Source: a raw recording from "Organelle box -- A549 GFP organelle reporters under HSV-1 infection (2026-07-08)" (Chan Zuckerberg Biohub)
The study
Live A549 human lung adenocarcinoma cells, each well carrying one GFP-tagged organelle marker, are left uninfected or infected with mCherry-tagged herpes simplex virus 1 (HSV-1) at MOI 3 and imaged on an Andor Dragonfly spinning-disk confocal. The collection films different organelle markers with and without infection.

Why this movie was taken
It is one uninfected control field; 14 control and 21 infected fields share this marker. Top left: GFP-tagged ATP1B3, a plasma-membrane marker (maximum projection, which may not span the cells' whole depth). Top right: label-free phase reconstructed from brightfield, one plane. Bottom left: the virus's mCherry channel, one plane; no virus was added to this well. Bottom right: Hoechst (DNA), one plane. There are 7 frames, at 0, 3, 6, 9, 12, 15 and 18 h after virus was added to the infected wells; 0.351 µm per pixel. Cells can move, divide or detach unseen between frames. Fluorescence has fixed contrast and gamma 0.7, and the brightest parts can saturate. Bleaching, drift and focus are uncorrected. Fields of one well may overlap and are not independent replicates. The field was not chosen for what it shows and may be uneventful.

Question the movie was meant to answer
Without virus, what do the cells, their ATP1B3 signal and their nuclei look like over 18 h, as a comparison for infected wells?

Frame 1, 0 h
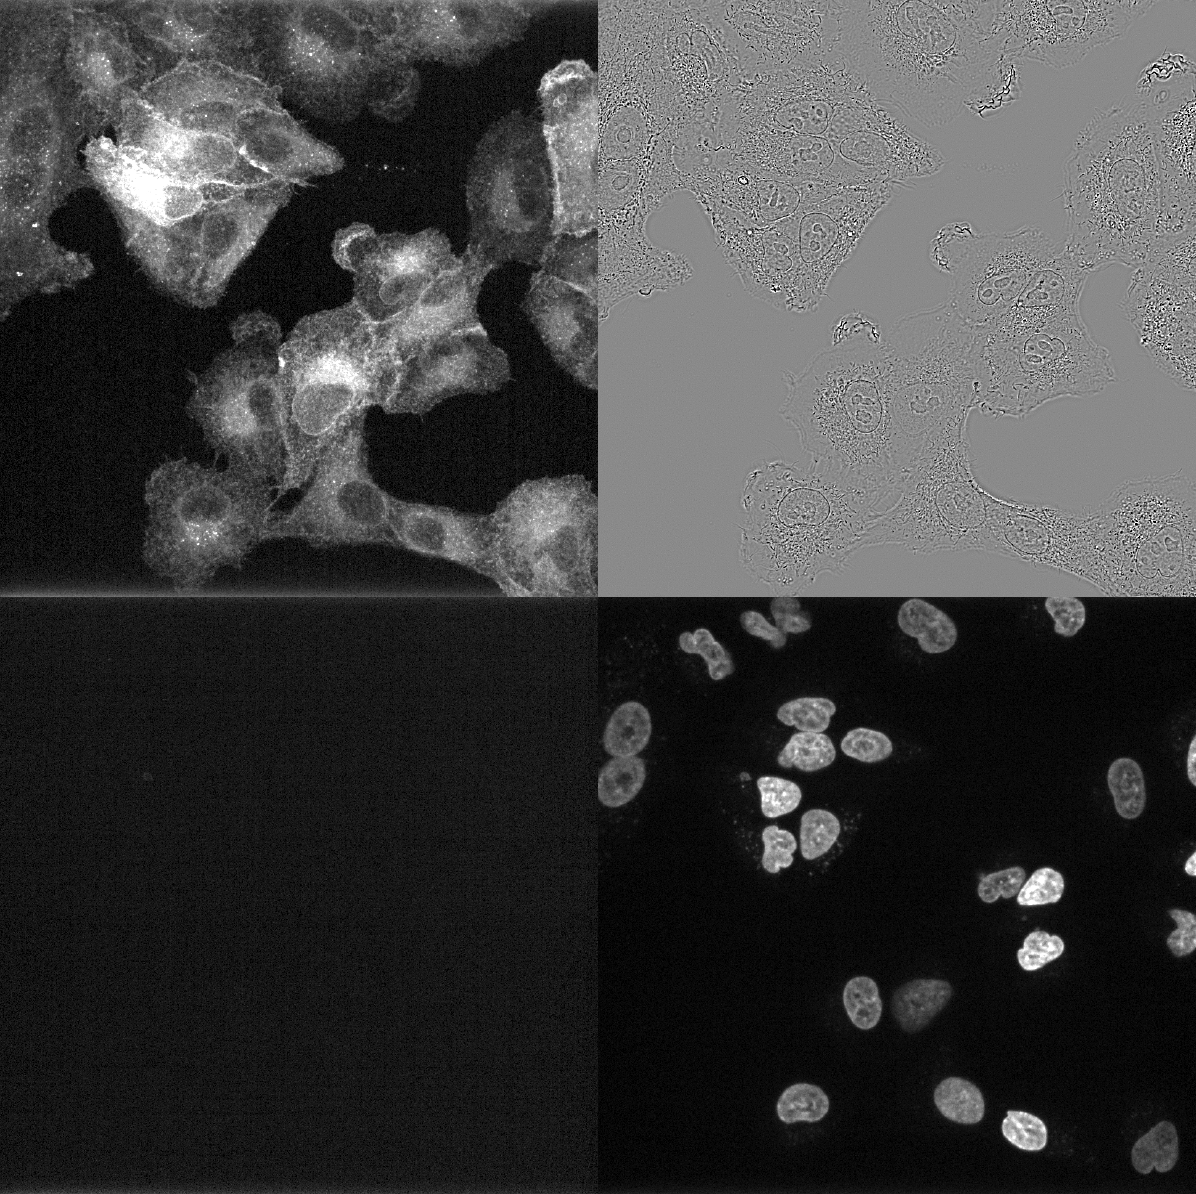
These A549 cells, a lung adenocarcinoma line, are spread in sub-confluent islands, joined to neighbours but with free edges where they can crawl. ATP1B3 is the β3 subunit of the Na⁺/K⁺-ATPase. From other work, β subunits pair with the catalytic α subunit in the ER, and only assembled pairs leave for the Golgi and plasma membrane (PMC8192048), where the pump exports three Na⁺ for two K⁺ and so sustains ion gradients and cell volume. HSV-1 can remodel membranes, secretory traffic and nuclei; this well shows what those look like without virus.

At 0 h the cells look healthy and well attached. ATP1B3 outlines cell–cell contacts, where two membranes abut, and fine protrusions at free margins. It also fills a juxtanuclear zone and puncta, probably Golgi and endosomes, and rims the nucleus of one strongly expressing cell, as expected for ER-held protein. Expression differs widely between cells, and the brightest cluster saturates. Several cells raise folded ruffles at free edges, visible in phase and in ATP1B3, suggesting active motility. The nuclei are all in interphase, oval to lobed, with clear nucleoli; none has condensed mitotic chromosomes. Hoechst specks around some nuclei could be dye in vesicles or cytoplasmic DNA. No cell carries mCherry in its cytoplasm, as expected without virus. One small body beside the brightest cell's nucleus is faintly positive in both Hoechst and mCherry, so it is more likely autofluorescent or engulfed material than viral product.

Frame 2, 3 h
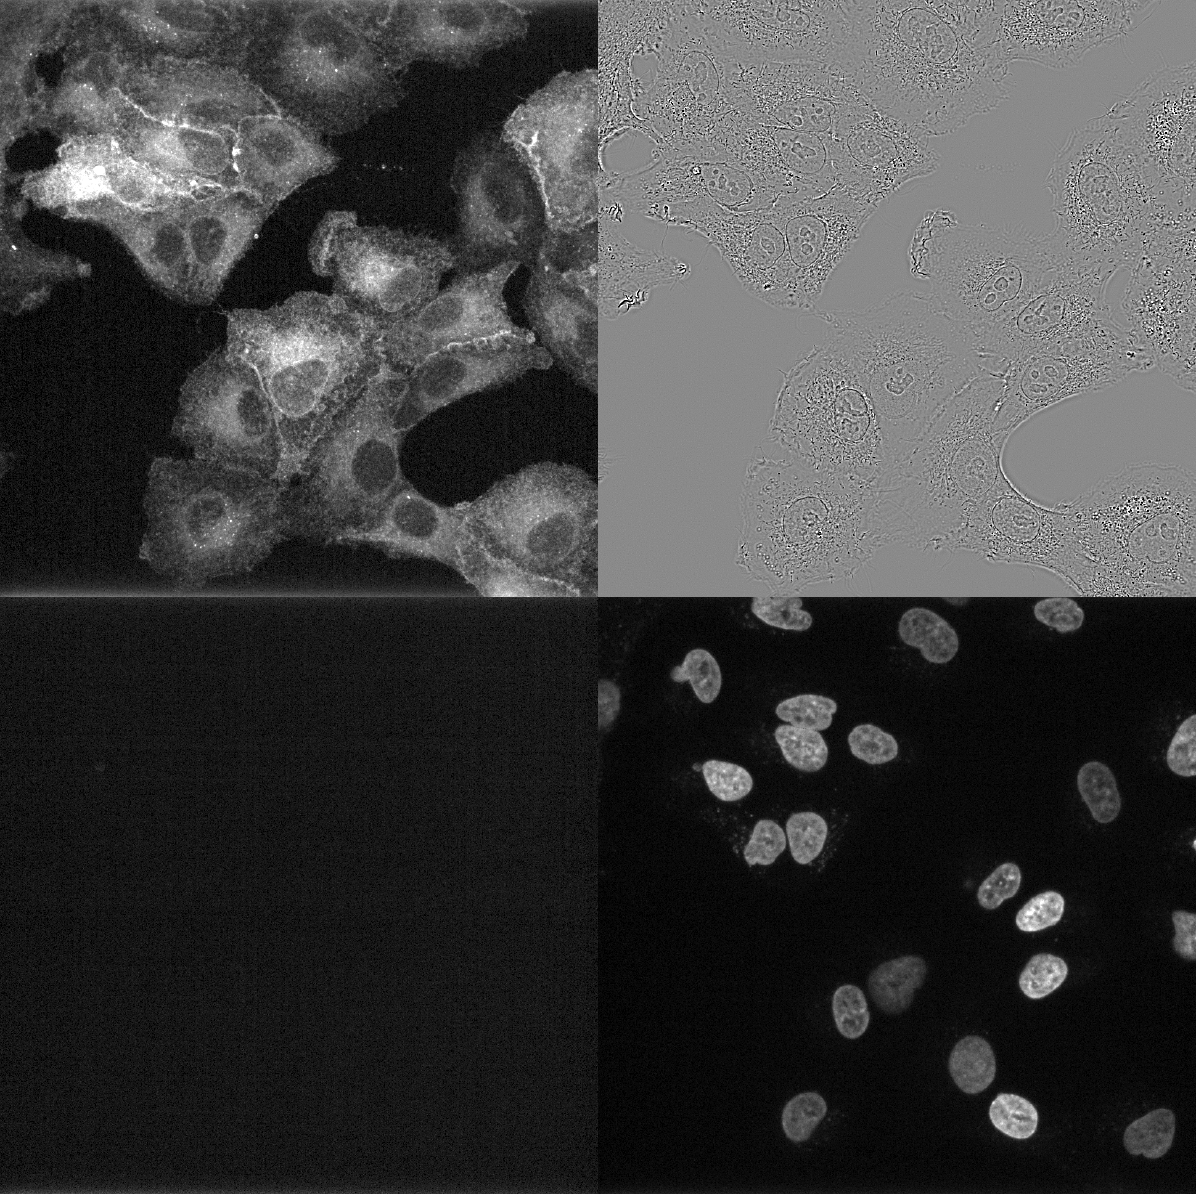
These uninfected cells spent the interval crawling and re-spreading while staying joined. The strongly expressing cell of the upper cluster moved its body and nucleus outward, roughly 19 µm, toward space opened as cells at the field's edge withdrew. The upper-middle cell now has a broad, thin lamella where a folded ruffle stood at 0 h. Another ruffle has vanished and a third persists, so protrusion is turning over, presumably through Rac-driven actin assembly. The central island's concave free edge has drawn into a smooth arc, suggesting contractile actin cables under tension.

ATP1B3 still marks the surface and juxtanuclear membranes, and some contacts are now longer and sharper, including a scalloped one in the central island, probably interleaved or overlapping membranes. The bright cluster saturates less, perhaps from spreading or bleaching.

Several lobed nuclei look smoother, possibly from changed cytoskeletal load or focus. No mitosis is visible. The faint mCherry spot has travelled with the crawling cell and stays beside its nucleus, so it sits inside that cell, where it now also stands out in ATP1B3; no cell has filled with mCherry. Nuclear shape therefore varies without virus.

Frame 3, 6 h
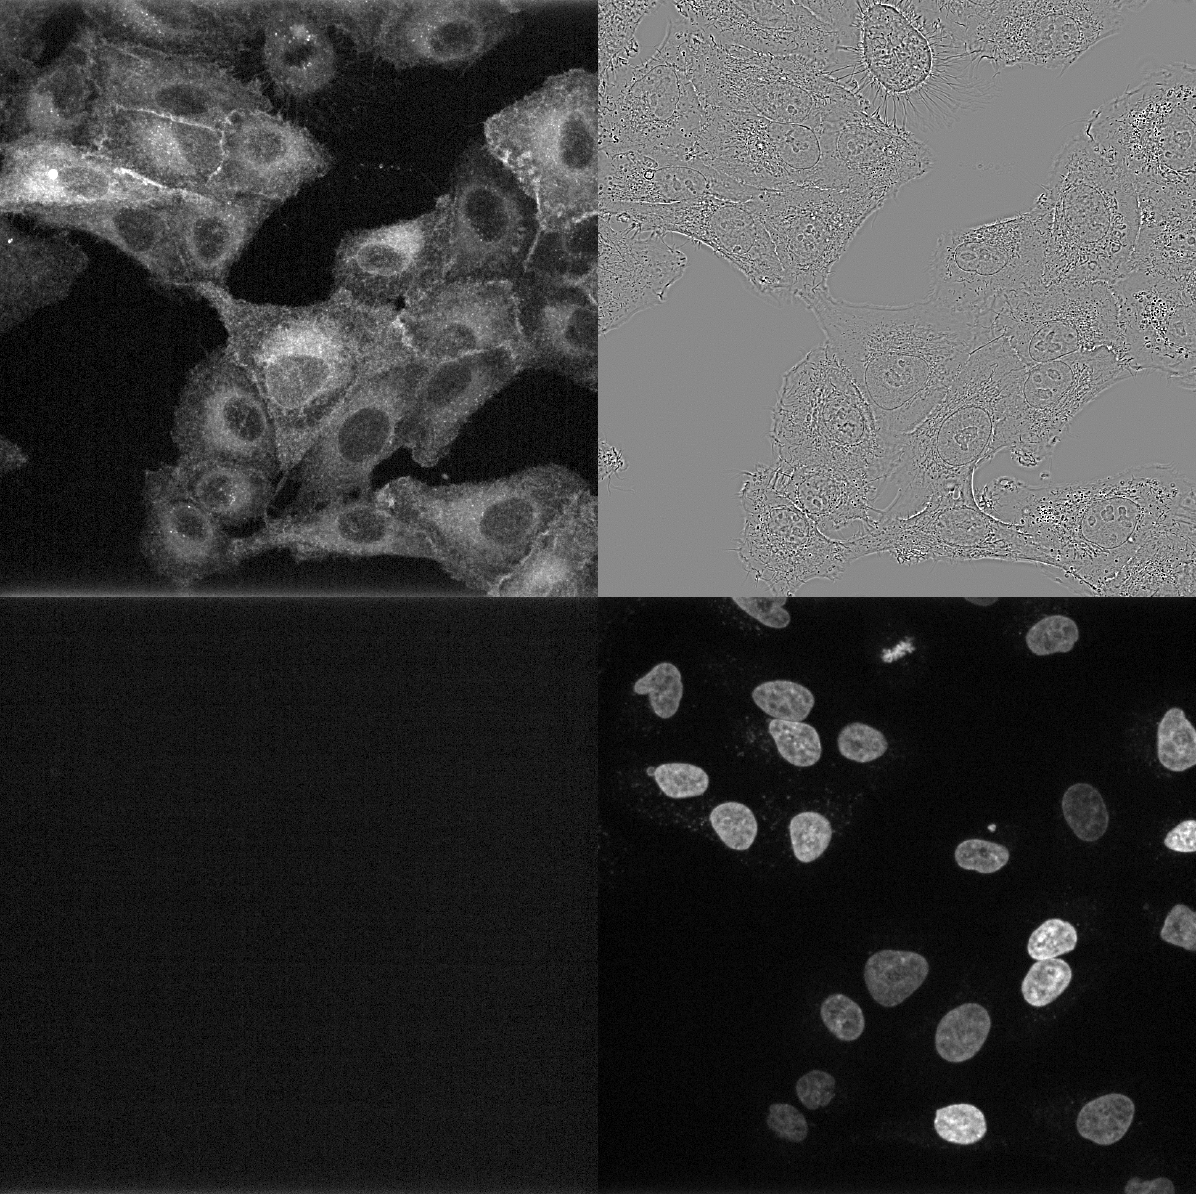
The uninfected cells are proliferating. The large upper cell, whose nucleus was bilobed and in interphase at 3 h, is now in mitosis, apparently metaphase. Its chromosomes form a compact plate, its body has rounded, and retraction fibres still anchor it. From other work, Cdk1 triggers focal-adhesion loss (PMC9106588), while actomyosin contraction and hydrostatic pressure round the cell (PMC4696517). Its ATP1B3 is concentrated in several spots, probably endosomes or Golgi fragments; other mammalian cells cut membrane recycling in mitosis (PMC2198941), which would trap surface proteins inside. Rounding alone therefore cannot indicate infection.

At the lowest left edge of the central island, two small, dim nuclei in adjoining cells replace one larger nucleus, so that cell probably divided unseen.

The other cells keep crawling. The central cell now reaches the upper island through a narrow process, its neighbour's folded ruffle has withdrawn, and a protrusion breaks the smooth concave arc. Some bright ATP1B3 contacts have dimmed, perhaps through rearrangement or bleaching. mCherry shows only the faint body in the strongly expressing upper cell, now weaker.

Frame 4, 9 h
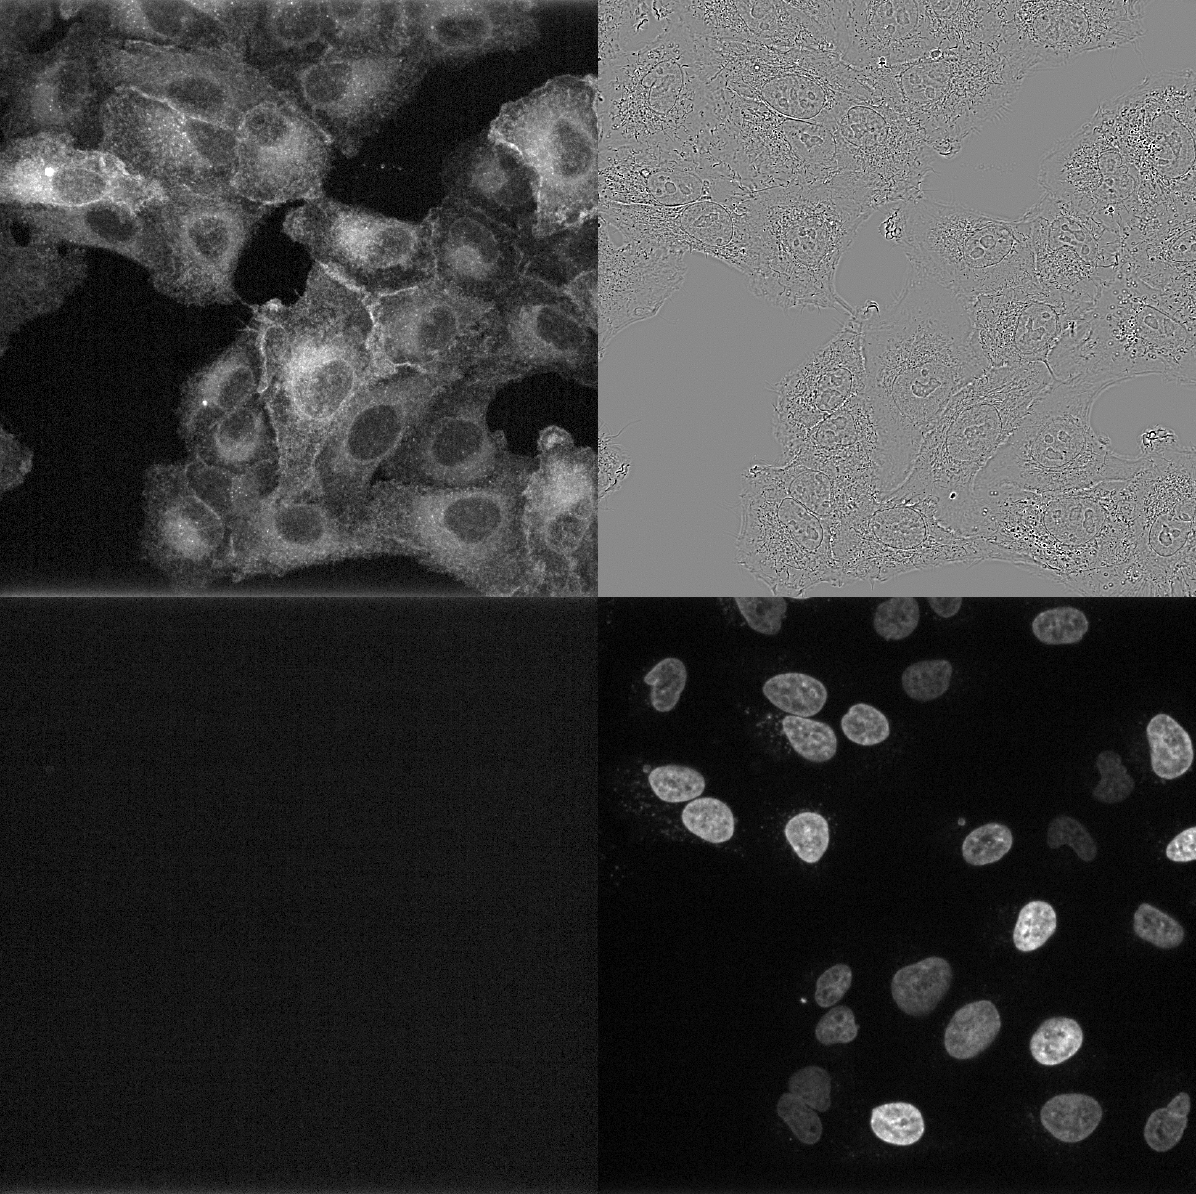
Division continues without virus, and the metaphase cell has finished mitosis. Two smaller, dim interphase nuclei in adjoining, flattened cells replace its plate, so chromosome separation, nuclear reassembly and re-spreading all fit within 3 h. From other work, Cdk1 inactivation and restored integrin adhesion permit this. Two more cells probably divided unseen: one at the central island's left side and one at its upper right each gave way to two smaller nuclei. The latter pair is dim and indented, but its mother was already the dimmest nucleus in view, so weak Hoechst here reflects both division and a low starting level, not damage. The earlier lowest-left pair has enlarged, consistent with G1 growth and supporting that division.

The islands are also closing gaps. Two touching nuclei in the central island have separated as one cell moved about 21 µm toward the lower cells. The central cell's narrow bridge has largely retracted, while its upper neighbour extends a ruffled front toward the upper island. Several ATP1B3 contacts around these cells are brighter, so bleaching alone cannot explain earlier dimming. mCherry still shows only the faint body in the strongly expressing upper cell.

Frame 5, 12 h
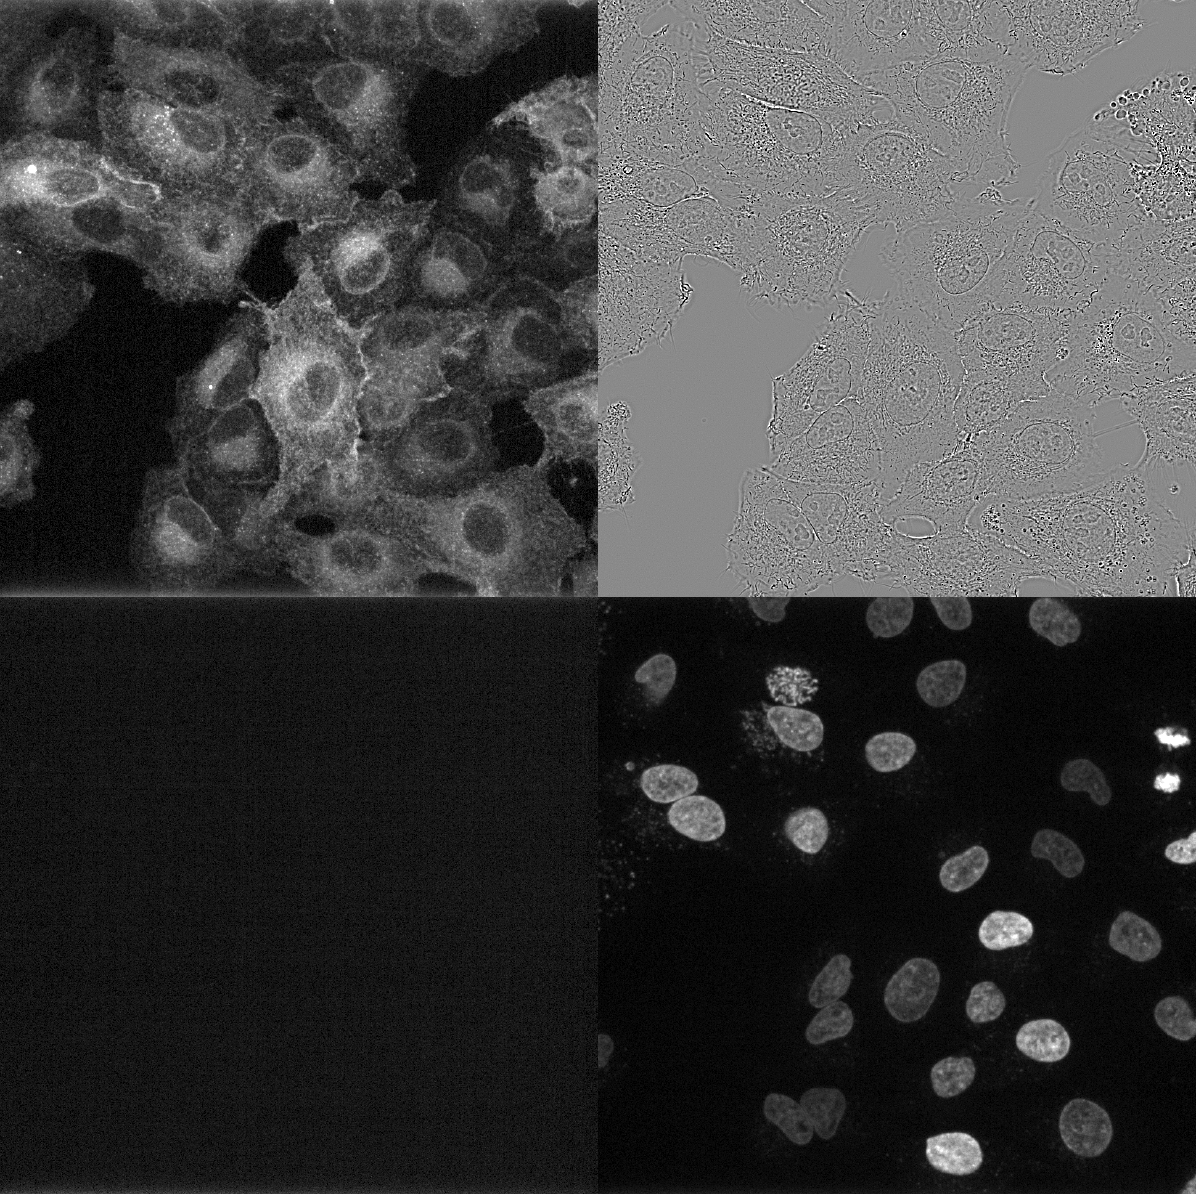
Proliferation continues without virus, with three cells at different points of division. One upper-island cell is in late prophase or early prometaphase: its chromosomes have condensed into separate clumps within the old nuclear area, yet the cell is still flat, so condensation precedes rounding here. The strongly expressing cell at the right edge is in late anaphase or telophase, with two compact chromatin masses about 16 µm apart and two rounded bodies outlined by ATP1B3. Its margin blebs, probably from cortical contraction during cytokinesis. In the central island, two smaller nuclei replace one large interphase nucleus and together carry about as much Hoechst signal as it did, so that cell probably divided unseen and its daughters have already re-spread.

Upper and central islands now meet along a broader front, where older bright ATP1B3 contacts have dimmed as cells rearranged. Beside the prophase cell, denser Hoechst specks lie in the juxtanuclear region where ATP1B3 puncta cluster, favouring endosomes or lysosomes over free cytoplasmic DNA. Bleed-through is unlikely, because the brighter juxtanuclear ATP1B3 of the central cell gives no Hoechst signal. The mCherry body in the strongly expressing upper cell has faded to a trace, and no cell has filled with mCherry.

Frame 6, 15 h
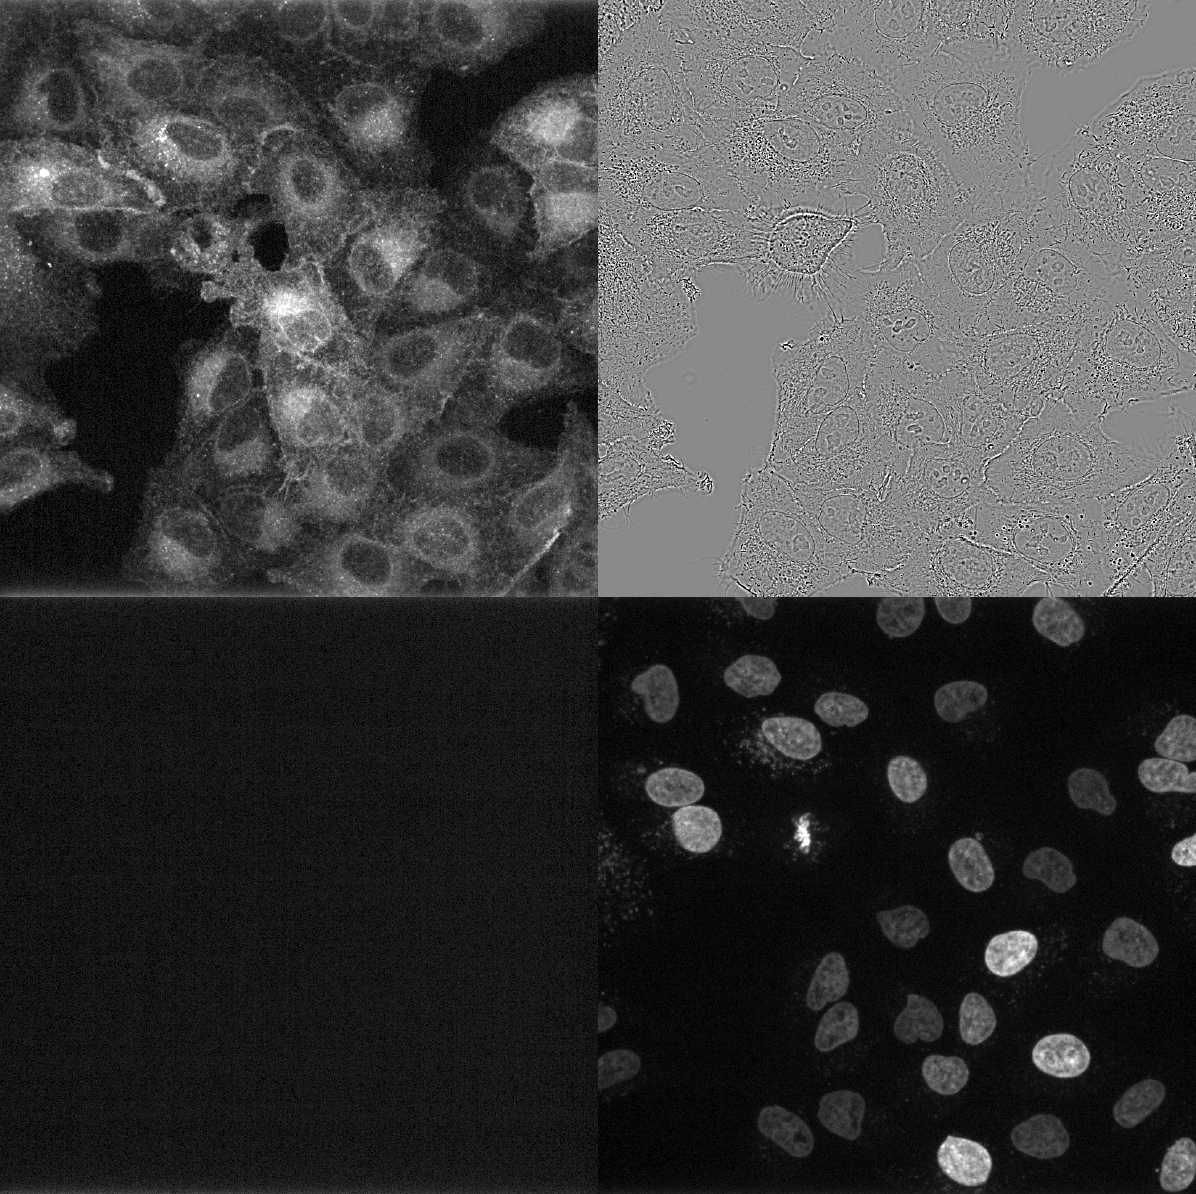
Proliferation continues without virus. The prophase cell has divided: two flattened interphase cells replace it. The right-edge telophase pair has also re-spread, with decondensed nuclei, an ATP1B3-marked border between the daughters and no visible blebs, consistent with blebbing being part of cytokinesis rather than injury.

Their neighbour at the upper island's lower edge, in interphase at 12 h, has reached metaphase. It has an edge-on plate, a rounded body with retraction fibres, and ATP1B3 gathered in vesicle-like spots, as in the earlier metaphase cell.

Two more cells probably divided unseen. The strongly expressing central cell's large nucleus is replaced by two smaller ones about 34 µm apart. Both presumed daughters express strongly and concentrate ATP1B3 beside indented nuclei, probably reassembled Golgi. Lines of ATP1B3 crossing these nuclei suggest envelope folds. At the lower right, another large nucleus gives way to two smaller ones, each with about half its Hoechst signal.

Two cells at the left edge extend ruffle-tipped processes into the gap; whether they are sisters or migrants is unclear. No mCherry is detectable: the faint body has lost that signal but keeps its ATP1B3 signal, so the loss is probably bleaching.

